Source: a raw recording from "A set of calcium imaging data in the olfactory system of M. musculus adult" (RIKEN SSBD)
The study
In vivo two-photon GCaMP imaging at several levels of the adult mouse olfactory system (sensory neurons, their axon terminals in glomeruli, mitral/tufted cells), comparing activity during nasal airflow and during odors at several dilutions.

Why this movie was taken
It is one of many recordings, not chosen for its content, and may be uneventful. It tests increased nasal airflow (rates unknown) under artificial sniffing, one cycle per 0.6 s (inferred). The signal is inferred to come from mitral/tufted cell dendrites in glomeruli; GCaMP variant and genotype are not recorded. Both panels show the same 509 x 24 µm strip (0.66 µm per displayed pixel). Top: gray fluorescence, fixed contrast, lightly smoothed. Bottom: dF/F against the mean of 36-41 s, blurred 4 µm: black no change, red +30%, yellow +80%, white +150% or more, blue -25%, cyan -50%. There are 264 frames, 0.106 s apart, each the mean of 3 scans, covering 36.0-63.9 s of a 70 s recording. Stimulus times are not recorded; onset near 43 s is inferred from other trials in the series, and the end is unknown. No motion or bleaching correction, so movement, focus drift or bleaching can mimic signal changes.

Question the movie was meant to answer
Does fluorescence in the strip change when nasal airflow is increased, and if so where, when, in which direction, and with any relation to the sniff cycle?

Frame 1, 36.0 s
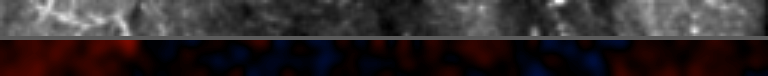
This strip crosses the olfactory bulb's glomerular layer, where sensory axons expressing the same odorant receptor converge and excite the apical dendritic tufts of mitral and tufted cells, probably the GCaMP-filled processes seen here. Periglomerular and short-axon cells shape that transfer by inhibition. Calcium enters the tufts through glutamate receptors and voltage-gated channels, so GCaMP reports synaptic drive and spiking, smoothed by its slow kinetics. In other work, many olfactory sensory neurons also respond to air pressure, so airflow alone can drive glomeruli in time with sniffing. Raising the flow tests whether this mechanical input excites the tufts, suppresses them through local inhibition, or changes their locking to the 0.6 s cycle.

The tissue is now in its presumed pre-stimulus state, with artificial sniffing probably already supplying rhythmic input. Thick, branching dendrites stand out at one end and a dense, bright patch of neuropil at the other, probably separate glomeruli, with dimmer tissue and a few bright spots between them. Calcium signal sits slightly above the baseline mean in the branched region, and more weakly in the dense patch, while parts of the intervening tissue fall slightly below it. These differences could reflect sniff phase, spontaneous activity, bleaching or slight movement; one frame cannot separate them.

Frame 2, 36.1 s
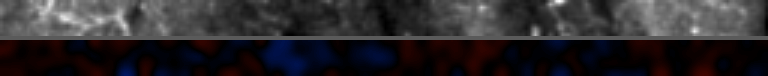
The tufts show no clear response over this tenth of a second, as expected before the presumed flow increase. The slight calcium elevation across the branched dendrites has mostly faded to baseline, while part of the dim tissue between the putative glomeruli has dipped a little further below it. The dense patch at the far end stays close to baseline, with only weak, scattered positive spots.

A falling phase of sniff-locked input could lower calcium this way, since a drop of about 5% is small enough to be ordinary GCaMP decay between bouts of firing. One step covers only about a sixth of a cycle, however, so it cannot separate that from noise, and in dim neuropil a little noise becomes a sizeable fractional change. The dendrites move sideways by no more than about 0.1 µm, so lateral movement is an unlikely cause, though a slight change of depth is not excluded. The earlier elevation of the branched region therefore looks transient rather than a sustained difference in activity.

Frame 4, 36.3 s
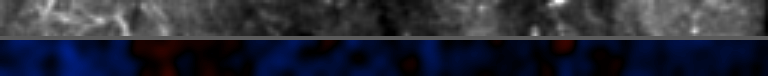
The tufts now sit slightly below their baseline mean along most of the strip, still before the presumed flow increase. Signal in the branched dendrites falls first and stays low, and the dense patch at the far end follows. The dip is small, about 7% among the branched dendrites and 4% in the dense patch.

Two putative glomeruli falling nearly together could reflect a shared trough in sniff-driven input: about half a 0.6 s cycle has passed since the mild elevation at 36.0 s. Residual calcium would then be clearing from the dendrites between bouts of sensory input, with or without local inhibition. The tissue just beside the branched dendrites stays flat within its noise, so the dip stops at their border, as a signal confined to one glomerulus would. A slight focus change is still possible. If sniffing drives the dip, it should reverse toward a peak near 36.6 s and repeat each cycle.

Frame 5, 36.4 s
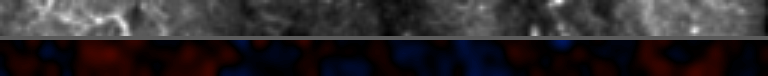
The tufts in both putative glomeruli return from the shallow dip to slightly above baseline, while the dim tissue between them climbs back to about its baseline. A new bout of sniff-driven sensory input could do this: glutamate from the axons would depolarise mitral and tufted dendrites, and GCaMP can brighten within a tenth of a second even though it dims slowly. The two tuft-rich areas end highest, while the narrow gap beside the dense patch barely changes, which argues against a strip-wide change in brightness.

The reversal comes on time for a 0.6 s cycle, since a trough near 36.3 s should be followed by a rise toward a peak near 36.6 s. The branched dendrites regain about 10% in this single step, whereas the preceding fall of about 13% took 0.3 s, the fast-rise, slower-decay shape expected of GCaMP. The step is the largest so far, though one reversal cannot establish a rhythm, and a small depth change could contribute.

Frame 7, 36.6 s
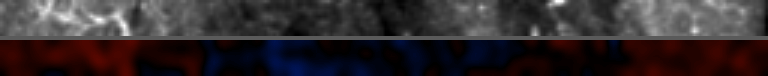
The tufts in both putative glomeruli carry the rise that began at 36.4 s to a clearer calcium peak near 36.5 s. By 36.6 s the branched dendrites have partly faded, while the dense patch at the far end holds most of its smaller gain. The peak reaches only about 10% above baseline in the branched dendrites and 6% in the dense patch, but it is broader and stronger than the earlier fluctuations.

A bout of sensory input shared by the two glomeruli would explain the joint rise, with slow calcium clearance and GCaMP unbinding leaving a tail. The high-low-high sequence since 36.0 s roughly suits a 0.6 s sniff cycle, though one cycle cannot establish locking. The dim tissue between them stays slightly below baseline instead, which argues against a uniform brightness change. Inhibition from neighbouring glomeruli could cause that, but noise in dim neuropil is as likely. Movement locked to breathing is a weaker rival if, as in other artificial-inhalation work, the mouse breathes through a tracheal tube while a separate flow drives the nose (PMC8578712).

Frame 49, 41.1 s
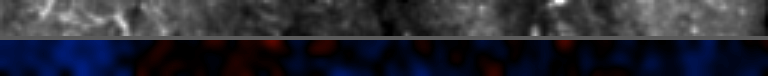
The tufts remain in their pre-stimulus state, with the same dendrites in place and no sustained calcium gain or loss over these 4.5 s. The low signal now in both putative glomeruli is one phase of a continuing fluctuation. Both were low near 40.5 s, rose to a shallow peak near 40.8 s and sank again by 41.1 s, within the range seen earlier.

This repeats every 0.6 s through the interval, which is strong evidence for a sniff-rate rhythm. The branched dendrites fall slightly before the dense patch in this cycle, perhaps because the two glomeruli receive input with different timing or clear calcium at different rates. The dim tissue between them joined this rise instead of dipping, which weakens the 36.6 s suggestion of inhibition there. The branched dendrites fall by about 14% over 0.3 s, a pace GCaMP can follow: in anaesthetised mice without odor, GCaMP6f in many tufted cells tracks the sniff cycle (PMC7378796). Bright dendrites and dim neuropil in this region change by nearly the same fraction and the rhythm stops at its border, so calcium explains it better than movement.

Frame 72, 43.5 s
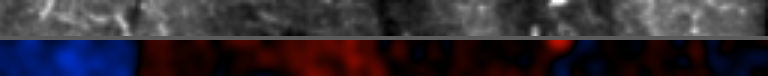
The tufts near the presumed airflow onset still follow their shallow cycle, but the tissue between the two putative glomeruli now goes the opposite way. Calcium signal in the branched dendrites was low at 42.9 s, peaked near 43.1 s and fell to about 13% below baseline by 43.5 s, the deepest trough so far. The dense patch rose less and, after a brief dip, is back near baseline.

The new feature is a rise of about 8% in the dim middle tissue, well above its earlier fluctuations. It may be the first sign that stronger flow is recruiting a glomerulus with its own input and timing. The zone between it and the branched dendrites gains only about 3%, so the sharp edge beside them is made mostly by their own fall, and the two changes need not share a border. Local inhibition could deepen the branched region's trough, but so could its usual sniff phase. The middle rise appears within one frame, so it would need to grow, persist or recur with later sniffs to count as a response.

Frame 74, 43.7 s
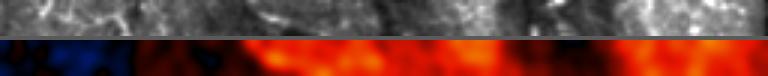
The tufts of several putative glomeruli now fire up together in a large calcium transient, probably the first clear response to increased airflow. Tissue in the middle of the strip leads, averaging about 23% above baseline by 43.6 s when the brighter neuropil beside it and the dense far patch are at about 15%; by 43.7 s all three average 33-36%, with hot spots near 50%, well beyond the earlier cycle. Stronger flow could activate pressure-sensitive sensory neurons in greater number or synchrony, so their axons release more glutamate and drive calcium into mitral/tufted dendrites.

The rise stops at sharp borders while the dendrites stay within about 0.2 µm of their place, so movement alone is an unlikely cause. The branched dendrites stay below baseline but are recovering, which suits weak mechanical input or lateral inhibition superimposed on their usual cycle. A weakly changing zone separates them from the strong response, so they probably belong to a different glomerulus. Whether the response locks to sniffing needs later cycles.

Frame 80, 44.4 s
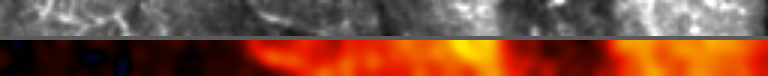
The responding tufts hold their calcium gain through about one sniff cycle, as expected if stronger airflow keeps driving their sensory axons. Each region follows its own course: the dense far patch averages about 50% by 43.9 s, eases to 41% by 44.2 s and climbs back to 51% by 44.4 s. The dimmer middle tissue ripples similarly between about 24% and 35%, while the brighter neuropil beside it reaches about 53% on average and nearly 80% at its strongest spots. That divergence splits the middle response into at least two zones, probably glomeruli with different input strength. The ripple suits sniff-timed drive arriving before calcium clears, though one cycle cannot prove locking.

The branched dendrites keep their 0.6 s cycle but lose its positive peaks: they reach only baseline at 43.8 s, sink to about -9% at 44.1-44.2 s and return to baseline by 44.4 s, where earlier cycles peaked up to 10% above it. This clipping hints at lateral inhibition or a pause in their own firing as neighbours fire. Their sideways shift is under 0.2 µm and their sharpness does not follow the signal, so movement is a less likely cause. The narrow gap between the active zones gains only 10-14%, which argues against a strip-wide artifact.

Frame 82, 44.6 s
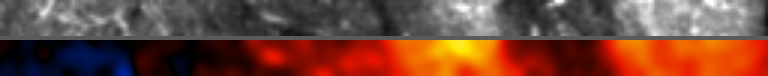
The responding tufts enter the falling phase of their cycle unequally, which supports separate glomerular units with different drive. The dim middle tissue falls from about 33% above baseline to 20%, while the brighter neuropil beside it edges up to its highest level, about 57% on average near 44.5 s, and has barely begun to ease. Their border is now sharp, strengthening the two-zone reading at 44.4 s. The dense far patch has started down, from 51% to 43%. Strongly driven tufts probably keep enough calcium between sniffs to bridge the trough, while weakly driven ones lose a larger share of theirs.

The branched dendrites also turn down again, to about 4% below baseline, on the way to the trough due about 0.6 s after the last one at 44.1-44.2 s. Lateral inhibition could still be holding down their peaks, but this fall is no larger or quicker than in the pre-stimulus rhythm, so it needs no added explanation. Thick dendrites and dim neuropil lose nearly the same fraction of their signal over these cycles, so a rhythmic focus shift is not needed to account for it.

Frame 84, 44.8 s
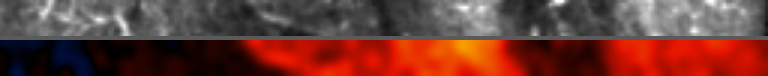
The responding tufts are now out of step: the dim middle tissue starts to regain calcium while the strongly driven zones are still losing it. The middle tissue bottoms near 19% at 44.7 s, then climbs to about 24% above baseline by 44.8 s. The brighter neuropil beside it slides from about 55% to 41%, and the dense far patch from 43% to 27%. A new sniff probably reaches the middle glomerulus first; it also led the response at 43.6 s, about two cycles ago. The others may receive input later in the cycle, or their larger calcium loads may still be clearing.

The dense patch's continued fall shows that its easing at 44.6 s was an early stage of decline rather than a held plateau, though it stays well above baseline. The branched dendrites reach a trough of about -8% at 44.7 s and recover nearly to baseline by 44.8 s, on cycle. Their sharpness does not change with the signal, so this looks like the continuing calcium rhythm rather than focus movement. The trough is shallower than at 43.5 s, so any suppression of these dendrites is not deepening.

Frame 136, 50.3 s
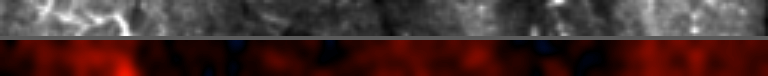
The tufts have lost most of their airflow response, chiefly in the first two seconds of this interval, and a shallow, sniff-rate rhythm rides on what remains. By 50 s the brighter middle neuropil and the dense far patch stay about 8-20% above baseline through a whole cycle, down from roughly 30-50%, and the dim middle tissue only a few percent above it. Either the flow increase has ended or the drive has weakened through sensory-neuron adaptation, reduced axonal glutamate release or inhibition; without the stimulus end time these cannot be separated. A gain lasting this long points to weak continuing drive or slow drift rather than residual calcium.

The branched dendrites switch from clipped to enlarged peaks while their neighbours are still active: they reach about 9% at 45.0 s and 14-16% at 45.6-46.2 s, above any pre-stimulus peak, when the far patch is still up by 20-30%. They later swing between about -5% at 50.1 s and 12% by 50.3 s. If inhibition held them down at onset, it lasted only about two sniffs before being overcome; weaker, delayed airflow drive of their own is as likely. The dense patch lags them by about 0.05 s on average.

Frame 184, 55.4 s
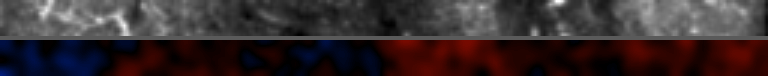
The tufts have mostly settled back into their shallow sniff-rate rhythm, but the brighter middle neuropil keeps a small calcium gain, so recovery differs between putative glomeruli. The dense far patch now falls close to baseline in its trough and rises only about 10% at its peak near 55.3 s. The middle neuropil stays roughly 7-15% above baseline throughout the cycle and ends sharply at the dark gap beside it. Such an offset, little changed since 50.3 s, is too long-lived for slow GCaMP decay alone, which weakens the residual-calcium explanation. Weak continuing sensory drive is more likely, though slow local focus drift is possible.

The branched dendrites now swing about evenly around baseline, from about -6% at 54.9 s to +6% at 55.2 s and below again by 55.4 s, so their raised peaks have returned to the pre-stimulus range. They peak together with the dim middle tissue and about 0.1 s before the dense patch and the brighter neuropil. The two middle zones therefore keep different sniff phases as well as different response sizes, which again supports separate glomeruli with their own input timing.

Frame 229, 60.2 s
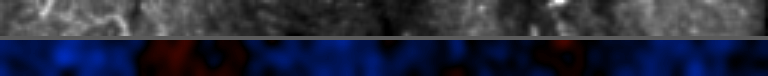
The tufts lose their remaining airflow gain in about 1.5 s near 56 s and then oscillate below their pre-stimulus level across most of the strip. Averaged over the sniff cycle, the dense far patch goes from about 6% above baseline to nearly 10% below, the brighter middle neuropil from about 10% above to 5% below, and the branched dendrites and dim middle tissue from near baseline to about 6% below. By 59.6-60.1 s the far patch swings between about -12% and -3%.

The far patch and brighter neuropil fall furthest, by roughly the tail of response they had kept on top of the shared drop, so the extra flow may have stopped here. However, regions that had lost their tail drop too, and at the same time the fine bright dendrites and spots lose contrast against their surroundings, which points to a small change in focal depth. The tissue just beside the branched dendrites stays slightly positive. So abrupt a step after stable recording is not bleaching, but it could combine lost sensory drive with the focus change. The 0.6 s rhythm continues, with the branched dendrites slightly ahead of the dense patch on average.

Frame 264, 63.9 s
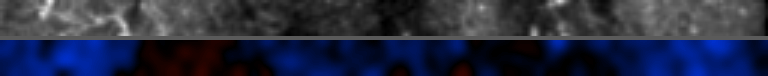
The tufts still follow the shallow sniff-rate rhythm below their pre-stimulus level, with no second airflow response. The branched dendrites climb from about 13% below baseline at 63.2 s to near baseline at 63.6 s, then sink back by 63.8-63.9 s. The dense far patch now stays below baseline all cycle, easing only to about -8% near 63.6 s, whereas it reached about -3% at 60.1 s. A brief after-effect of airflow, such as depressed axon terminals or lingering inhibition, should be fading, so this persistence favours a lasting focus change, and the dimmed fine dendrites still show one. Uniform bleaching is unlikely, because the tissue beside the branched dendrites stays slightly positive and the middle tissue does not keep declining.

Overall, the sharply bordered gain from 43.5 s remains the best evidence that stronger airflow excites particular glomeruli. The 0.6 s rhythm keeps nearly the same phase throughout, stops at glomerular borders and scales bright and dim structures alike, so it is probably calcium driven by the artificial sniff. The branched dendrites lost their positive peaks for only the first two sniffs of the response, which may be brief inhibition but stays unproven.

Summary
In the glomerular layer, sensory axons drive the dendritic tufts of mitral and tufted cells, and GCaMP reports the resulting calcium. From 36 to 43 s the tufts showed only a shallow 0.6 s rhythm, up to about 10% in the branched dendrites. The dim middle tissue began to rise at 43.5 s, and by 43.7 s several sharply bordered zones, probably separate glomeruli, had fired up together. Region averages peaked near 35% in the dim middle tissue, 50% in the far patch and 57% in the brighter middle neuropil, with spots near 80%. Stronger flow probably recruited pressure-sensitive sensory neurons, though traces of odor in the air are not excluded. The branched dendrites lost their positive peaks for two sniffs, then showed larger peaks than before while their neighbours were still active.

The brighter middle neuropil lost more than half its gain by about 46.5 s, then kept a tail near 10% until about 55.5 s. Adaptation or reduced axonal release could explain this while flow continued. Near 56 s most regions fell below baseline within about 1.5 s and stayed there, apart from their rhythm. Loss of the extra flow and a small focus change probably both contributed.

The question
Largely answered. Fluorescence rises when airflow presumably increases: the dim middle tissue leads at 43.5-43.6 s, and the brighter middle neuropil and far patch follow within about 0.1 s. The narrow gap between these zones responds weakly, the tissue beside the branched dendrites hardly at all, and the branched dendrites are briefly held down, then modestly raised. Sharp borders and lateral shifts below 0.4 µm make movement an unlikely cause. The 0.6 s rhythm runs throughout with nearly constant phase; the dim middle tissue peaks with or just before the branched dendrites, the far patch 0.03-0.07 s after them and the brighter neuropil about 0.1 s after. It stops at region borders and scales bright and dim structures alike, so it is probably calcium locked to the artificial sniff, as GCaMP6f shows in many tufted cells without odor (PMC7378796). Without a sniff trace this stays an inference. Unknown stimulus times leave causation and the OFF phase uncertain.

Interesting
1. The brighter middle neuropil shows a large early response, then a weak tail of about 10 s. Sensory-neuron adaptation, presynaptic depression or inhibition could cause this. The decline is clear; its cause is uncertain. Recording axon terminals and tufts together, with known flow timing, would locate it.

2. The branched dendrites lost their positive peaks at 43.8 and 44.4 s, then reached 14-16% by 45.6-46.2 s, above any earlier peak. This could be brief lateral inhibition overcome by delayed drive. Confidence is moderate for the pattern, which is a single trial, and low for inhibition. Repeated trials with local GABA-receptor block would test it.

3. Most regions step below baseline near 56 s. Bleaching cannot explain so abrupt a change. The far patch and brighter neuropil fall furthest, as if flow had stopped, but fine dendrites lose contrast at the same moment, which suggests a focus shift. Confidence is high for the step, low for its biology. A calcium-insensitive second fluorophore and a recorded flow trace would separate the two.

